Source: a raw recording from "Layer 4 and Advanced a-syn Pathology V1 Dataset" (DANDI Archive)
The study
Alpha-synuclein preformed fibrils, which seed Lewy-like aggregates, were injected into mouse primary visual cortex (V1). Neuronal calcium was then imaged in vivo, in layer 4 at 3-6 months after injection and, in other mice, at an advanced stage of pathology.

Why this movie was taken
It is one of many runs made to follow V1 activity. Live Scnn1a-Cre:GCaMP8s mouse 1998 is filmed by two-photon microscopy 3 months after injection; the file does not say whether it received fibrils or was a control. GCaMP8s, targeted mainly to layer 4 excitatory neurons, brightens when they fire and does not label aggregates. The run is labelled DG, read as drifting gratings; stimulus times are not stored. Left: fluorescence, fixed contrast. Right: dF/F of the same field against each pixel's 30th percentile in this clip, 0% black to +80% white; fine speckle is noise and embossed edges are tissue motion. The clip covers 59.6 s (150 frames, about 0.4 s apart), excerpted from a longer run, with four 10 Hz raw frames averaged per frame, so brief events are blunted. Frames were rigidly aligned, smoothed and downsized; bleaching was not corrected. Scale is not recorded; orientation may be rotated or mirrored.

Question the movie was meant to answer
Which cells in this field change their calcium signal during the visual stimulation run, when, and how much do they do so together?

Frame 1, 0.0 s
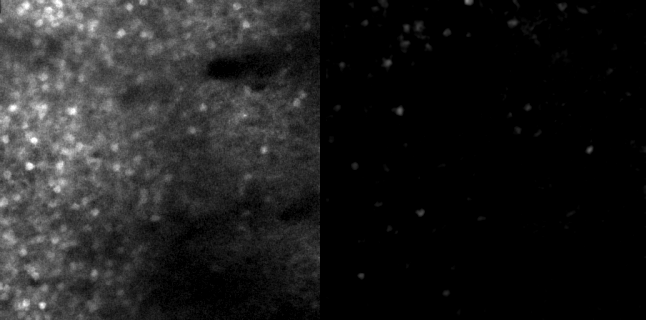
These are mostly layer 4 excitatory neurons of mouse V1, the cortical cells that receive much of the visual thalamus's input and pass it to other layers. When such a neuron spikes, calcium enters through voltage-gated channels and binds GCaMP8s, which brightens and then fades over a fraction of a second or more as calcium is cleared. Drifting gratings should recruit different subsets of cells depending on their preferred orientation and direction, so this run asks who responds, when, and who responds together. In the wider study, the concern is whether alpha-synuclein aggregates disturb that activity; this mouse's treatment is not stated.

The labelled somata are packed as small round bodies along one side of the field and thin out toward the other, where weaker expression or shadowing by overlying vessels could both explain the dimness. The elongated dark gaps are probably blood vessels, which lack the indicator.

The network is in a sparsely active state. Only a scattering of soma-sized spots stand modestly above their own baselines, including one clear cell and a loose group nearby, while the neuropil between them stays dark. Many resting-bright cells show no dF/F signal, so their brightness probably reflects indicator level or steady calcium rather than a current burst.

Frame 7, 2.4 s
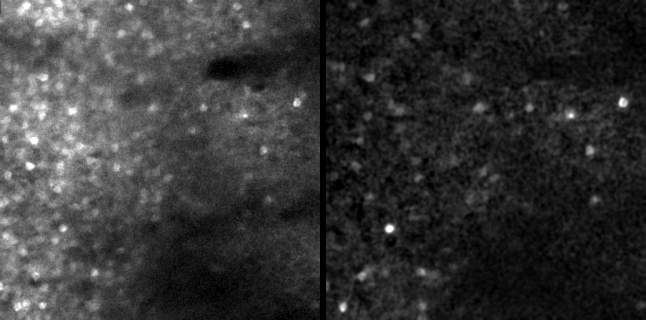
The network moves from near silence to a broad, low-level rise in calcium, with a few neurons firing strongly. From about 1.2 s, a faint dF/F signal spreads through the tissue between somata, probably from calcium in the dendrites and axons that make up the neuropil. A grating onset or an arousal change could drive it. A small focal shift could contribute, since several resting-bright cells also fade.

One neuron in the densely labelled region starts brightening at 1.2 s, reaches the top of the scale by 1.6 s and stays there through 2.4 s. That plateau probably reflects repeated spiking, though indicator decay and the display ceiling hide its detail. Across the field, a second cell climbs sharply only between 2.0 and 2.4 s, while a neighbour has been moderately raised since 1.2 s. These strong responses are staggered rather than synchronous, consistent with different tuning or response delays, but stimulus times are needed to tell.

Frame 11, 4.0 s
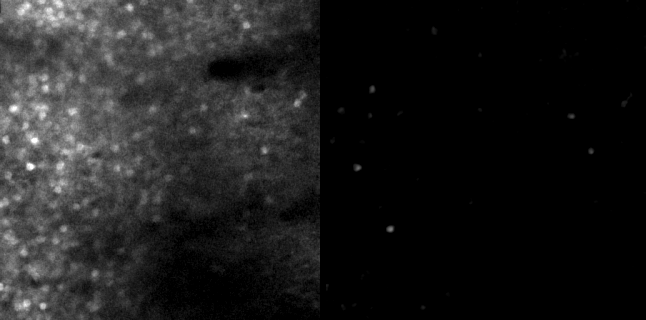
Activity passes to different neurons as the earlier responders decline. The near-edge cell that rose last falls from 2.4 s, and the strongest neuron stays near the display ceiling until about 3.2 s before fading, as expected when spiking slows and calcium is cleared. On the densely labelled side, one soma strengthens from 2.8 s. Another becomes prominent at 3.2 s, just as its immediate neighbour weakens. Such staggering among adjacent cells fits the intermixed tuning known in mouse V1, although a small depth shift could also exchange neighbouring somata.

Between 3.6 and 4.0 s the whole field loses about a sixth of its fluorescence in one step and returns to its level before the bout, leaving only a few active somata above baseline. The loss is largest where indicator is brightest and small inside the vessels, so it is not mainly lost background light. Neuropil calcium clearance is possible at this speed: in fly visual neurons GCaMP8s falls by half in about 0.2 s (PMC10060165). The tissue also moves slightly in this step, so a focus change may add to it. The surviving cells were probably still calcium-loaded, and their apparent dimming in this step cannot be read as reduced firing.

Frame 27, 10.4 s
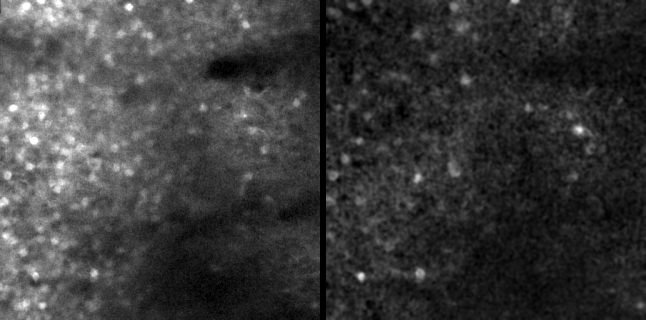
The network moves through two loosely grouped bouts of firing, each drawing on a partly different set of neurons. In the first, two nearby cells in the sparsely labelled region strengthen together by 6.0 s, weaken by 7.2 s and are nearly silent at 8.4 s, while the soma left active at 4.0 s slowly fades on the dense side. Both sparse-side cells had also been raised from 1.2 to 3.6 s, so this pair is recruited twice. In the second bout, another sparse-side cell flares by 9.2 s. Short processes beside it brighten too, so calcium probably fills its proximal dendrites as well as its soma.

Two densely labelled neurons, modestly active at 6.0 s, return in the second bout, but one is strong by 9.2 s and its partner only by 10.4 s. Shared drive is possible, but their timing is not fixed.

Diffuse signal also rises, falls by 8.4 s and returns. At 10.4 s it looks strongest in well-labelled tissue, but the fractional rise in the shadowed tissue is at least as large, so its distribution does not single out neuropil. Ring-like somata appearing there could also reflect a focal shift.

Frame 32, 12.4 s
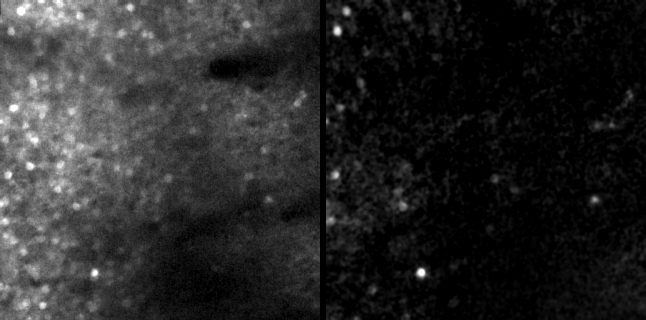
Firing passes to another set of neurons while the tissue physically moves, probably because the mouse moved. The sparse-side cell that flared earlier fades from 10.4 s and is lost by about 11.6 s, as its proximal processes also dim, consistent with calcium being cleared. Another sparse-side neuron emerges at 11.2-11.6 s and stays active through 12.4 s.

On the dense side, one of the two paired neurons drops out after 10.8 s, while the other remains moderately raised and then jumps to the display ceiling at 12.0-12.4 s, so their coupling is loose. An edge neuron is raised from 10.8 s onward, and two neurons near the upper dense-side corner are strong by 12.0-12.4 s. Smeared somata and embossed dark pits at 11.2-11.6 s make cell changes in those frames unreliable.

Diffuse signal peaks near 11.2 s and collapses by 12.4 s, even in poorly labelled tissue. Similar lows near 4.0 and 8.4 s suggest a roughly four-second rhythm, possibly stimulus-driven neuropil activity. Leaked screen light should lift unlabelled vessel interiors as much as tissue, yet those change little, which makes it an unlikely main cause. The repetition also makes an isolated focus shift less convincing.

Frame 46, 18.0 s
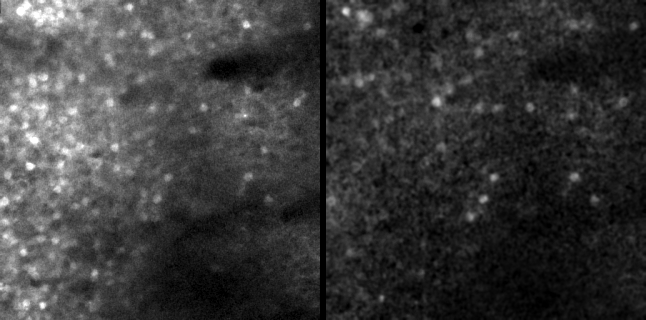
The network moves from a few strong, staggered bursts to a weaker response shared by many neurons. The densely labelled neuron at the ceiling at 12.4 s decays from after 13.2 s to a low level by 18.0 s, as expected when firing slows and calcium is cleared. Its immediate neighbour is raised from 13.2 s and peaks near 14.0-14.4 s, and another dense-side cell flares only around then.

A mid-field neuron jumps to the ceiling by 12.8 s and stays raised while fading. The cell beside it follows more weakly, and a third joins visibly at 18.0 s, so this cluster may share input without firing in lockstep. A sparse-side neuron turns on by 16.0 s and remains raised.

Between 17.2 and 18.0 s, many somata and the surrounding tissue brighten together, suggesting common visual or arousal drive, though a small focal shift could contribute. The fractional rise is about the same, roughly a tenth, over dense, shadowed and vessel-crossed tissue and a little larger on the sparse side. A rise that scales with labelled brightness argues against leaked screen light but fits either neuropil calcium or focus.

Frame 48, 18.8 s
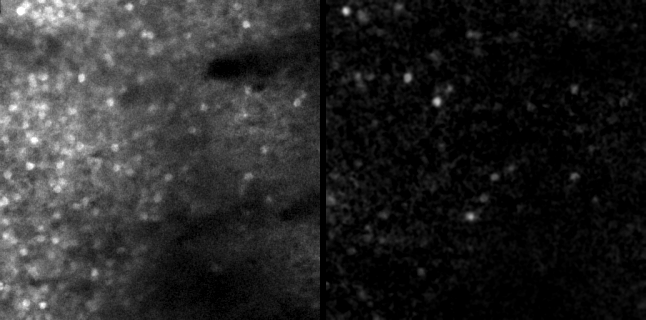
The shared rise collapses back to a few active neurons. On the dense side, one soma absent at 18.0 s switches on at 18.4 s and holds through 18.8 s. A nearby neuron, already active, peaks at 18.4 s and stays strong. In the mid-field cluster, one cell strengthens at 18.4 s and is still bright at 18.8 s while its two companions fade, so probable shared input still does not yield matched firing. The sparse-side neuron raised earlier also weakens after 18.4 s.

Between 18.4 and 18.8 s, the diffuse signal drops nearly everywhere, including poorly labelled tissue, and many faint somata go with it. GCaMP8s is fast enough for some of this to be calcium clearance, but a dark pit also disappears and the tissue shifts slightly, so it moved as well. The shared rise at 18.0 s was therefore probably part neuropil calcium and part focus. The surviving somata are the most reliable evidence of firing here.

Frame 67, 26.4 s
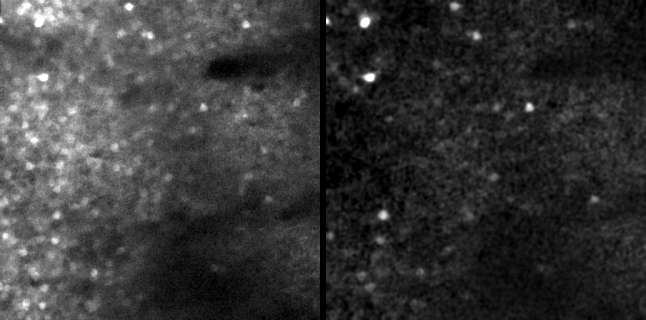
The network enters two strong bouts of firing that share several neurons. The earlier responders have mostly faded by 20.0 s. By 21.2 s a mid-field neuron reaches the display ceiling, and a dense-side soma brightens along with a halo and short processes, probably its calcium-filled dendrites. An upper-edge neuron is already rising then and is near the ceiling by 21.6 s, and another dense-side cell follows by 22.0-22.4 s.

The lull near 24.0-24.8 s does not silence them equally. Relative to its surroundings, the upper-edge neuron keeps most of its signal throughout, the second dense-side cell drops to about half, and the mid-field neuron to about a fifth. From 25.2-25.6 s the last two climb again, and all three are strong at 26.4 s, so one member fires nearly continuously while two are driven twice. The soma with processes recovers only weakly, while a nearby dense-side cell, modestly raised at 21.2 s, flares by 25.6 s. Shared visual or arousal drive could thus recruit a recurring core with changing partners.

At 24.0-24.8 s diffuse signal vanishes even from poorly labelled tissue. This low fits the suggested four-second rhythm, as do those near 16.8 and 20 s. The changes are far larger in labelled tissue than inside vessels, which favours neuropil calcium or focus over screen light.

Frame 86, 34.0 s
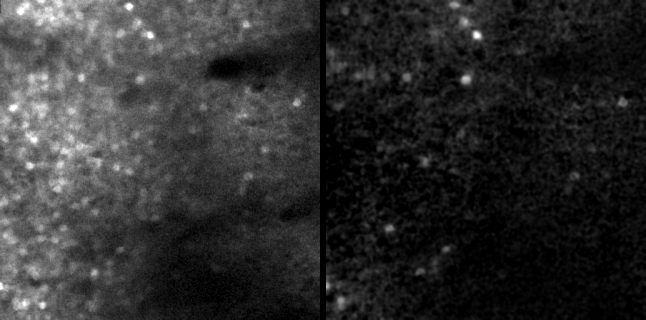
The network's shared bout breaks up and new groups of neurons are driven in turn. The mid-field member of the recurring core has nearly faded by 28.0 s. The upper-edge and second dense-side neurons leave the ceiling by 28.4 s as the whole field dims, but relative to their surroundings they stay well raised to 30 s and beyond, so cells that rise together do not stop together.

The dense-side cell that flared at 25.6 s falls to about a third by 28.0 s, then climbs again from 28.4 s to a higher peak at 30.4 s. A lower dense-side cell and another upper-edge neuron, both raised weakly or moderately near 26 s and dim by 28.0 s, also return by 28.8 s. These parallel second rises point to a shared drive that recurs. The two dense-side cells have largely faded by 32.8 s, when a corner cluster flares. By 34.0 s two neurons near the upper edge become the strongest responders: the one that rose in the two earlier bouts, and another newly prominent.

At 30.4 s many somata and the neuropil brighten together, consistent with common visual or arousal drive. The diffuse signal is lowest at 28.0 and 32.0 s, four seconds apart, which strengthens the suggested rhythm. The field-wide drop from 30.4 to 32.0 s also dims the somata, so it cannot be read simply as reduced firing.

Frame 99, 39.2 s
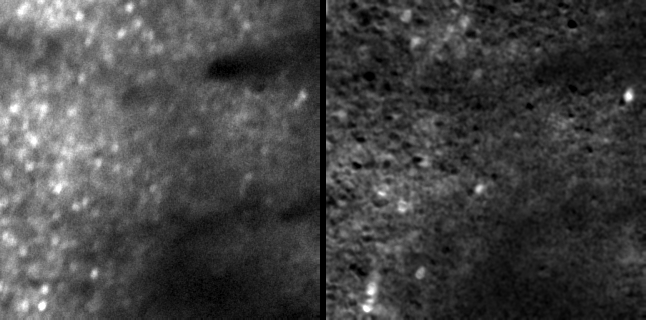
Firing passes gradually to new neurons, then a tissue movement disrupts the view, probably because the mouse moved. The two upper-edge neurons fade to near baseline by 36.8 s. Meanwhile a sparse-side soma and a short adjoining process brighten together, peak near 35.6 s and dim slowly, consistent with calcium filling a proximal dendrite. A dense-side neuron, faint at 34.0 s, builds to the display ceiling at 37.2 s, suggesting accumulating spikes rather than one brief burst. A lower neighbour flares at 34.8 s, is lost at 35.6 s and returns from 36.8 s. By 38.4 s it is strong alongside a corner neuron and an upper-edge cell, so some late firing is shared.

Diffuse signal rises at 38.4 s as dark pits appear where somata normally sit; by 39.2 s somata are smeared and displaced. Arousal accompanying movement can raise V1 activity, but here the shift alone could produce much of this rise, including the apparent flare of the sparse-side edge neuron.

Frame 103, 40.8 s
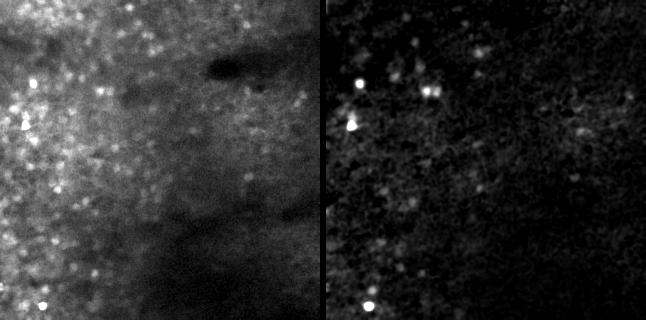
A new group of densely labelled neurons is firing strongly as the tissue settles back into place. By 40.0 s most of the dark pits have gone, one soma is at the display ceiling, and two touching bright bodies have appeared below it. The lower body intensifies by 40.4 s and stays bright, probably through continued spiking. Movement hid their onset, so their apparent synchrony is uncertain. In the corner, two neighbouring neurons hand over: the one active before the shift weakens, while the one below it, not distinct at 38.8 s, is at the ceiling from 39.2-39.6 s and holds there through 40.8 s. Its onset also falls within the movement, but its sharp, lasting signal makes real firing likely.

The best-timed recruitment is in two adjacent somata farther inward. One builds steadily from 40.0 to 40.8 s, and its neighbour joins only in the last step. Both rise while the diffuse signal falls across the field, so firing is much likelier than a background change. They may share input, but with different thresholds or tuning.

The sparse-side edge neuron fades as the tissue realigns, supporting a movement contribution to its flare, although calcium clearance could look similar.

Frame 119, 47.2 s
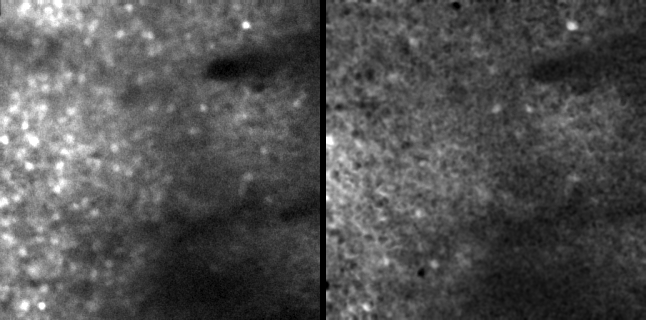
The network winds down one firing group, then recruits a new scattered set as calcium rises broadly through the tissue. The two adjacent inner somata fade together and are nearly silent by 44.0 s, so their offsets match better than their onsets did. The lower corner neuron stays near the ceiling until 42.8 s, then drops. The lower of the touching cells outlasts it and is still raised at 46.0 s, probably through prolonged spiking.

From 45.2 s an upper-edge neuron switches on, peaks near 46.0 s and holds. A dense-side edge cell fades as another replaces it. The mid-field neuron that led near 21 s flares again at 46.0 s, then weakens.

Diffuse signal climbs from almost nothing at 44.4 s to the strongest rise so far at 47.2 s, about four tenths above that low. The fractional rise is similar across dense, shadowed and sparse tissue, and the added signal scales with local labelling while vessel interiors gain little. That argues against added screen light, but neuropil calcium and a focus change both fit. Softened somata and dark pits show that tissue movement contributes, so individual firing at 47.2 s is uncertain.

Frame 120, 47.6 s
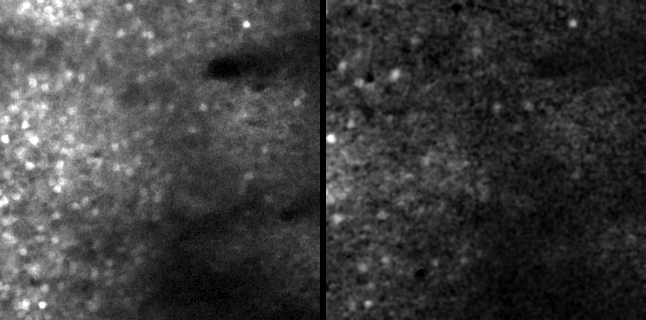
The broad rise collapses within 0.4 s as the tissue settles, leaving a scattered set of active neurons. Somata regain sharp outlines and most dark pits fill in while diffuse signal falls even in poorly labelled tissue, so returning focus probably explains much of the drop. A faint haze persists in the densely labelled tissue, so some of the rise may still be neuropil calcium that is now clearing.

The dense-side edge neuron stays at the display ceiling, probably through continued spiking, and the upper-edge neuron remains raised but dimmer. Three dense-side somata near each other now stand out, as does another lower down near the edge. Because movement blurred them at 47.2 s, they may have been firing already, so their apparent joint onset is not good evidence of synchrony. One soma farther inward is lost, through either reduced firing or realignment.

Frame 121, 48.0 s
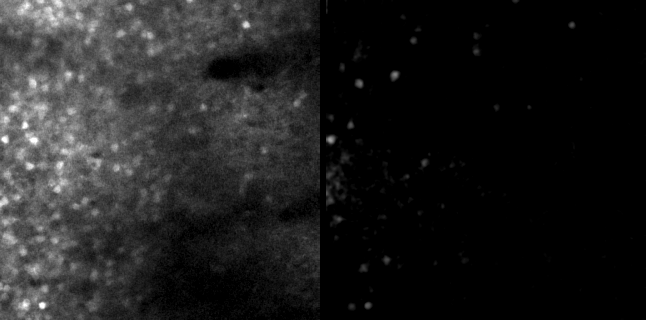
The network drops back to a sparse set of calcium-loaded neurons as the remaining diffuse signal disappears in a single 0.4 s step. Even poorly labelled tissue falls below its own baseline, while the raw somata keep much the same positions and sharpness. The loss is several times larger in brightly labelled tissue than inside the vessels, so lost background light is not the main cause. Clearing of neuropil calcium fits, and the low falls on the recurring four-second schedule, about four seconds after that of 44.0-44.4 s. A small depth shift may also contribute. The display floor hides how far the tissue fell.

The dense-side edge neuron drops below the display ceiling, and the upper-edge neuron and the mid-field pair also dim, but a shared drop makes this poor evidence of reduced firing. Two neighbouring dense-side somata remain distinctly raised, so their signal at 47.6 s was probably real activity rather than haze. A soma farther inward, barely separable from its surroundings before, now stands out mainly because the background fell.

A mottled patch persists along the densely labelled edge, probably local neuropil calcium, although residual displacement could produce similar texture.

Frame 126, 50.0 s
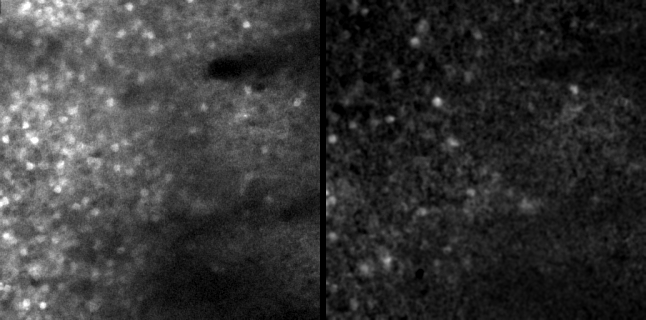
The network falls almost silent, then recruits a new scattered set of neurons as calcium signal rises through the tissue. By 48.8 s only a few somata stay above baseline. Of the two neighbouring dense-side cells, one is nearly gone by then and the other is lost in the haze by 50.0 s, so their offsets differ. The dense-side edge neuron weakens but stays raised, probably from lingering spiking or slow calcium clearance.

Two lower dense-side neurons brighten together at 49.2 s, before most of the diffuse rise, which makes renewed firing likely. Two inner somata stand out only at 50.0 s, one abruptly and the other after a faint start at 49.6 s. A pair near the upper edge also strengthens, so recruitment is again staggered.

The diffuse rise starts patchily at 49.2 s, earliest in the lower tissue including its shadowed part, and is field-wide by 49.6 s. That spatial lead fits spreading neuropil calcium better than a background-light step, which would lift the whole field at once. A new dark pit points to some tissue shift, leaving the sparse-side soma that appears beside a small vessel uncertain.

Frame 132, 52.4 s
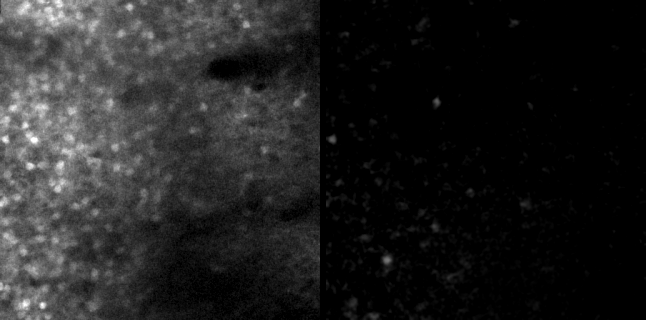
The network completes a staggered firing bout and then falls nearly silent. The inner soma that appeared abruptly at 50.0 s and the sparse-side soma beside the small vessel both reach the display ceiling at 50.4 s. The dark pit has gone and surrounding tissue rises little, so real firing now looks likely in the sparse-side cell I had called uncertain. Their declines differ: the inner soma holds until 50.8 s and is still faint at 52.4 s, while its distant partner is almost lost by 51.6 s, perhaps because it spiked less.

The two lower dense-side neurons that rose together at 49.2 s separate. One fades, while the other flares again at 51.2 s, with a short adjoining process that is probably a calcium-filled dendrite. A dense-side edge soma peaks later, near 51.6 s.

Diffuse signal drains over about 2 s, lingering longest in lower and densely labelled tissue. Neuropil calcium clearance fits this better than a single abrupt focus step, but the loss from shadowed tissue means background or depth changes could still contribute.

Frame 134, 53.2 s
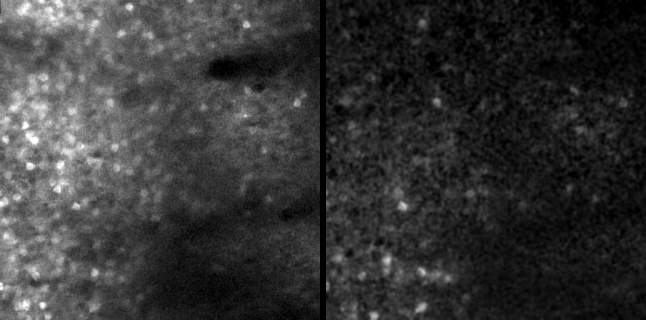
The network leaves its near-silent state and begins another bout, led by neurons in the lower, densely labelled tissue. One soma there stays active throughout. In a small group farther inward, the innermost cell brightens by 52.8 s, and its neighbour becomes the stronger one at 53.2 s. Higher up, another soma appears faintly at 52.8 s and strengthens clearly by 53.2 s, with a weaker cell beside it. The inner soma that reached the ceiling at 50.4 s, almost faded by 52.4 s, also rises again at 52.8 s, so it is driven in two successive bouts. These neurons may share a visual or arousal input yet reach threshold at different times, as in earlier bouts. Meanwhile the dense-side edge soma from the previous bout fades away, consistent with calcium clearance.

Diffuse signal rises first in lower and mid-field tissue, then reaches the upper and sparse regions by 53.2 s. The shadowed lower tissue gains the most relative to its own baseline, and the upper tissue lags. This sequence favours a neuropil calcium contribution. However, new dark pits and crisper raw somata at 53.2 s point to a tissue shift, so the neighbour's sudden prominence is less certain than the steadier rise of the higher soma.

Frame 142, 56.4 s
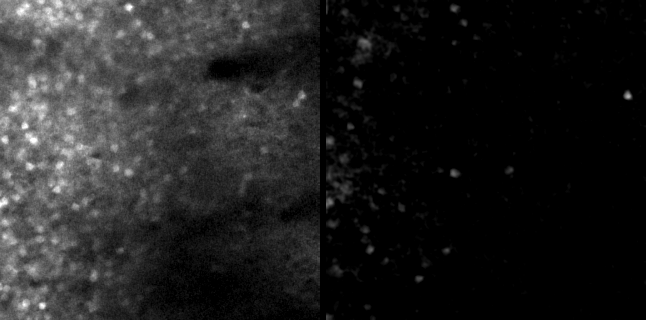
The network hands its activity from the lower dense-side group to dense-edge, mid-field and sparse-side neurons, then quiets. One dense-side soma reaches the display ceiling at 53.6 s but is no longer distinct by 54.4 s, a brief burst. By then an adjacent edge soma is at the ceiling, with a halo that is probably calcium in nearby processes and that covers its neighbour, and it weakens by 56.0 s. The lower group also fades, so the lead has passed on.

Two mid-field somata stand out at 54.4 s. One stays raised while fading to 56.4 s; the other disappears at 55.2 s and returns by 56.0 s, perhaps a second burst. A sparse-side edge neuron flares at 55.2 s, beside a resting-bright cell. It is the one that flared during the tissue shift near 39 s, and the texture is displaced again now, so movement may exaggerate its onset. It is still bright at 56.4 s although its surroundings have gone black, so firing is likely too.

Diffuse signal peaks twice, at 54.4 and 55.2 s, with a dip between, then falls to another low at 56.4 s, four seconds after that of 52.4 s. The second rise brings embossed texture, so movement probably contributes alongside neuropil calcium. The dense-side soma that reappears then is therefore uncertain.

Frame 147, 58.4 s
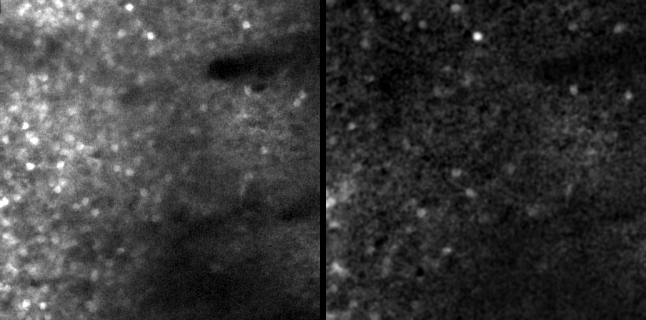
The network starts another staggered bout, and the lead passes to neurons near the upper edge. One soma there, not distinct at 57.6 s, flares by 58.0 s and reaches the display ceiling at 58.4 s. It is the upper-edge neuron that fired repeatedly between 26 and 36 s, so it is recruited strongly again much later. It far outpaces its surroundings and also brightens in the raw fluorescence, so strong firing is likely. Two sparse-side upper neurons peak around 57.6-58.0 s and then weaken. A soma beside the small vessel, probably the one active near 50.4 s, emerges only at 58.4 s.

Elsewhere, the sparse-side edge neuron and the persistent mid-field soma fade gradually, as expected from calcium clearance. A neighbour of the mid-field cell joins at 58.0 s, while a dense-side soma peaks at 57.6 s and declines.

Diffuse signal begins in dense and lower tissue at 56.8 s and reaches the upper sparse region by 57.6 s. This spread favours neuropil calcium, perhaps from visual drive or arousal, over a step of background light. However, new dark pits on the dense side at 58.4 s suggest that a tissue shift contributes.

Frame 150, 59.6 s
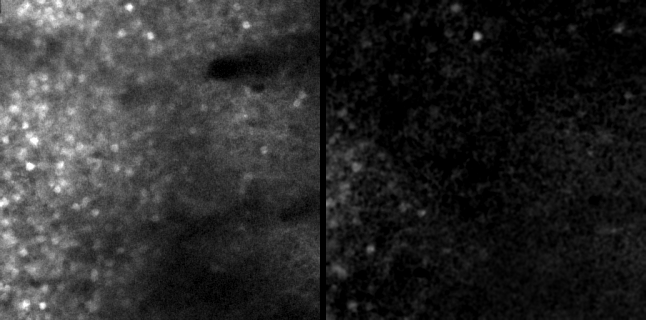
The network winds down from its last bout, and cells that overlapped in activity again stop at different times. The upper-edge neuron stays near the display ceiling through 58.8 s and is still bright at 59.6 s against nearly black surroundings, so its calcium load is real, probably from prolonged spiking. The soma beside the small vessel weakens at 58.8 s and is lost by 59.2 s, suggesting a briefer burst. The mid-field pair fades over the same period.

One dense-side soma runs the other way, faint at 58.8 s and clearest at 59.2 s while its surroundings darken. Its ring-like outline leaves some contribution from a focal shift possible. A lower soma that stands out at 59.6 s lies about where a dark pit was at 58.4 s, so realignment may explain it better than firing.

Diffuse signal drains first from upper tissue and lingers along the dense edge, consistent with neuropil calcium clearing, although the vanishing pits show that tissue movement contributes.

